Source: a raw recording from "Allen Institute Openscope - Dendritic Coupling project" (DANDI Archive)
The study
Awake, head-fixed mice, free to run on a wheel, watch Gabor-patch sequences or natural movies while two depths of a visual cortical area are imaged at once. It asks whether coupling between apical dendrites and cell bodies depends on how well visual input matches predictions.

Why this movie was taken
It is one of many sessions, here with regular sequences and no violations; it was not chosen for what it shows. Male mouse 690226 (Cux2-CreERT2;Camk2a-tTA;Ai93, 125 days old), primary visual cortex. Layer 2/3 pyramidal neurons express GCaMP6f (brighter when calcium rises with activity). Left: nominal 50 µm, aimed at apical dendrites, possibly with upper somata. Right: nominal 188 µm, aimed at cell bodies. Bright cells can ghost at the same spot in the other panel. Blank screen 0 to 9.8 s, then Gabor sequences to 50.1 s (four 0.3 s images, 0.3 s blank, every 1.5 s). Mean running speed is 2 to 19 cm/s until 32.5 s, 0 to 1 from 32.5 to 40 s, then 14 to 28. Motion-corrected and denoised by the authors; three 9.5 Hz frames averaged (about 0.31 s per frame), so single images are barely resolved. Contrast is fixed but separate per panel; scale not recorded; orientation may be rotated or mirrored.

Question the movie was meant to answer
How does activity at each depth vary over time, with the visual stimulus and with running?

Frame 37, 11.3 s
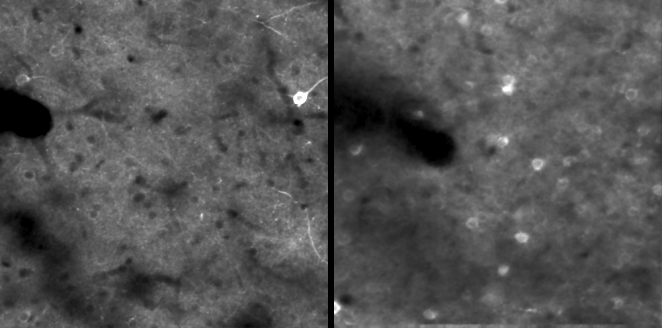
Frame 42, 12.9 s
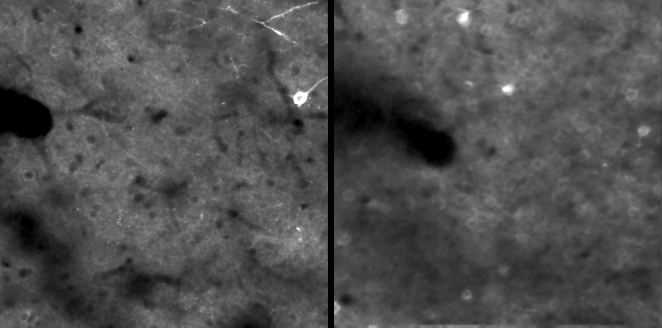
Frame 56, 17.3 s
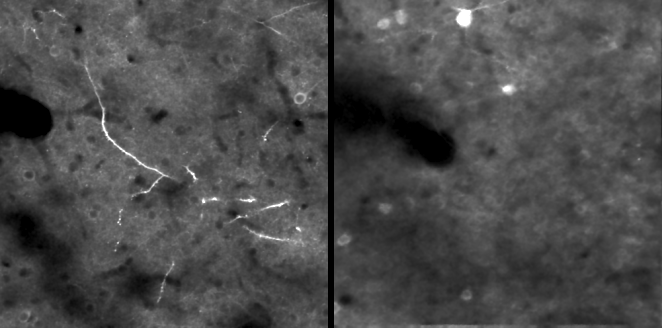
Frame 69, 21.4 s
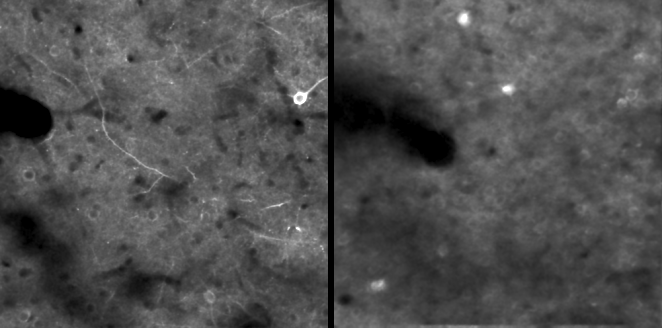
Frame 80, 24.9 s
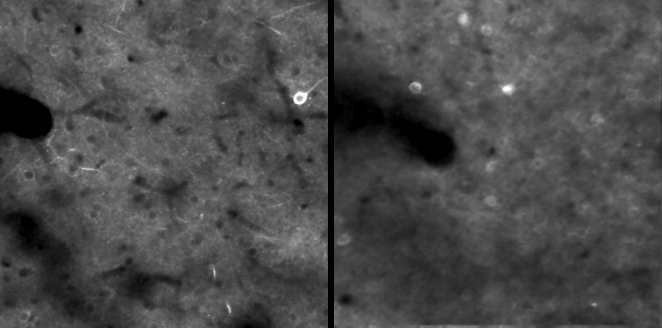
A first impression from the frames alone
One deep soma holds high calcium for about 10 s, through the slow-running lull that silences nearly all its neighbours. Frames: it is already strong by 12.6 s, brightest near 17.0 to 17.3 s, still bright at 18.6, 19.9 and 21.4 s when almost no other deep soma is active, and down toward its starting level by about 24.3 s. It is moderately raised at 42.9 s and bright again at 50.1 s, so this is not fixed expression. Established: GCaMP6f normally decays within about a second, so one burst should not last this long. Inference: the cell probably keeps firing across several Gabor sequences and across the drop in running. That would be persistent activity in one layer 2/3 neuron while the network around it is quiet. Impaired calcium clearance, or an unhealthy cell, would look similar. The notes rejected it as the forked arbor's parent but did not treat its duration as a result.

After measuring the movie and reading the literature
A bright cell fades slowly after repeated bursts
One unusually bright nerve cell stays lit for more than ten seconds, most likely because its calcium signal fades slowly after a run of bursts rather than because it keeps firing while its neighbours are quiet, and it shows the same slow fading 18 and 39 days later.

Two tests come first because they limit the claim. Spikes were not recorded, so late firing cannot be ruled out. And the test the first reader proposed, whether isolated events also fade over many seconds, did not come out cleanly: in pixels that never reach the display ceiling, 0 of 2 cleanly isolated events exceed the control 90th percentile.

The long brightness is real. The soma is the longest-lasting of 150 transient sites, 9.8 s above half maximum against a median of 0.63 s. Clipping exaggerates this: 92% of core pixels are at the ceiling at 17.3 s. A never-clipped ring falls to 1/e in 2.84 s, slow beside a control median of 0.63 s, though one control reaches 3.47 s.

The cell was driven in bursts. Its signal climbs at about 12.0, 13.2, 14.8 and 16.4 s, roughly once per 1.5 s Gabor sequence, with a last rise at 17.0-17.3 s. Then running slows, active sites fall from 8.9 to 2.5 of 150, and this cell makes no new step until 41.6 s. Its dendrites are near baseline by about 19 s, while the soma fades until about 28 s, later than the reader thought. So activity across several sequences is supported; steady firing through the lull is not.

The same cell, matched by registration, behaves this way 18 and 39 days later. Across the three movies, 5 of 5 train-ending events fall with a 1/e of 1.89-2.84 s, beyond each movie's control 90th percentile of 0.95-1.26 s. On the later days its dendrites fall in 0.45-0.81 s in three events. Slow fading after bursts is therefore a repeatable property of this cell, and it depends on preceding load.

The cause is untested. The cell looks filled and is about twice as bright as its surroundings at rest on the later days. Nucleus-filled GCaMP neurons with wider, slower transients are already reported (PMC9699699). But fill predicts decay only weakly across 378 sites, and a filled-looking cell in another mouse falls fast between bursts. Indicator load, saturation or altered clearance would fit as well. Against all of these, unconstrained deconvolution fits better than a pure decay by adding a shrinking input, so waning somatic firing keeps a probability of about 0.18.

Averaging and denoising are unlikely causes, since control sites processed identically fade fast. No paper on this dandiset was found. The claim concerns one cell. Its practical use is a caution: in such a cell, a soma that outlasts its dendrites may reflect the indicator and not weak coupling.

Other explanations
1. Continued but waning somatic firing after 17.3 s (about 0.18). For: near-normal decay of isolated events, and better free deconvolution fit. Against: no step rises, dendrites silent by about 19 s, the same smooth tail after 5 of 5 trains on three days. Spikes are needed to decide. The stronger reading, steady persistent firing through the lull, is less likely still, because the signal falls throughout.
2. Display clipping alone (below 0.05; it does inflate the 9.8 s width). Never-clipped pixels still fall slowly after trains.
3. Neighbour signal, motion or focus drift (below 0.02): checks.
4. Dying cell (below 0.05): in place and active with dendrites on all three days. Altered physiology is not excluded.
Strong calcium load in an otherwise ordinary, strongly bursting cell, versus excess or nuclear indicator, are sub-cases of the main explanation. A check favours a role for load; the two are not separable here.

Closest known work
PMC9699699 (opened; text only): nucleus-filled GCaMP6m neurons in mouse S1 show wider transients and slower on/off rates, worse with long expression; nuclear accumulation is also seen in layer 2/3 of transgenic GCaMP6f Ai148 mice. Same: filled-looking cells with broad, slow signals. Different: viral GCaMP6m for the in vivo kinetics, S1, group averages. Left as new: one Ai93 GCaMP6f cell in V1 followed over 39 days, slow after trains but near normal after 2 isolated events, with faster dendrites; its nuclear filling is inferred.
PMC5604087 (not opened; abstract): aberrant epileptiform events in GCaMP6 lines including Ai93; network events, not one slow cell.
PMC1950097 (not opened; abstract): somatic calcium enters the nucleus in hippocampal neurons.
PMC8060029 (not opened): spike-to-fluorescence calibration in layer 2/3 V1, the right reference, not used as evidence.

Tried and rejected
My first version said that isolated events meet the reader's refutation test; the never-clipped measurement does not support that, and it is withdrawn. Rejected measurements: exponential fits on clipped segments (tau 17-30 s); half-times begun at late first-unclipped frames; fall times of non-final events within a train, which include later bursts. Fill as sufficient cause: weak correlation, and a fast filled-looking cell in another mouse. The dark centre at peak is clipping over a brighter baseline. The first registration null (up to 0.54) was on a coarse grid that included zero shift; shifts over 20 px give at most 0.18. PMC3777791 is not in the open collection.
Data handling: three-frame averaging (0.31 s per frame) limits burst timing and fast decays but cannot make a multi-second tail; the authors' denoising could smear time, but control sites in the same movies fall with a 1/e of 0.63 s; contrast clipping does lengthen the apparent plateau; the 50 s excerpt limits the number of events; axial drift within the thin plane was checked only indirectly.

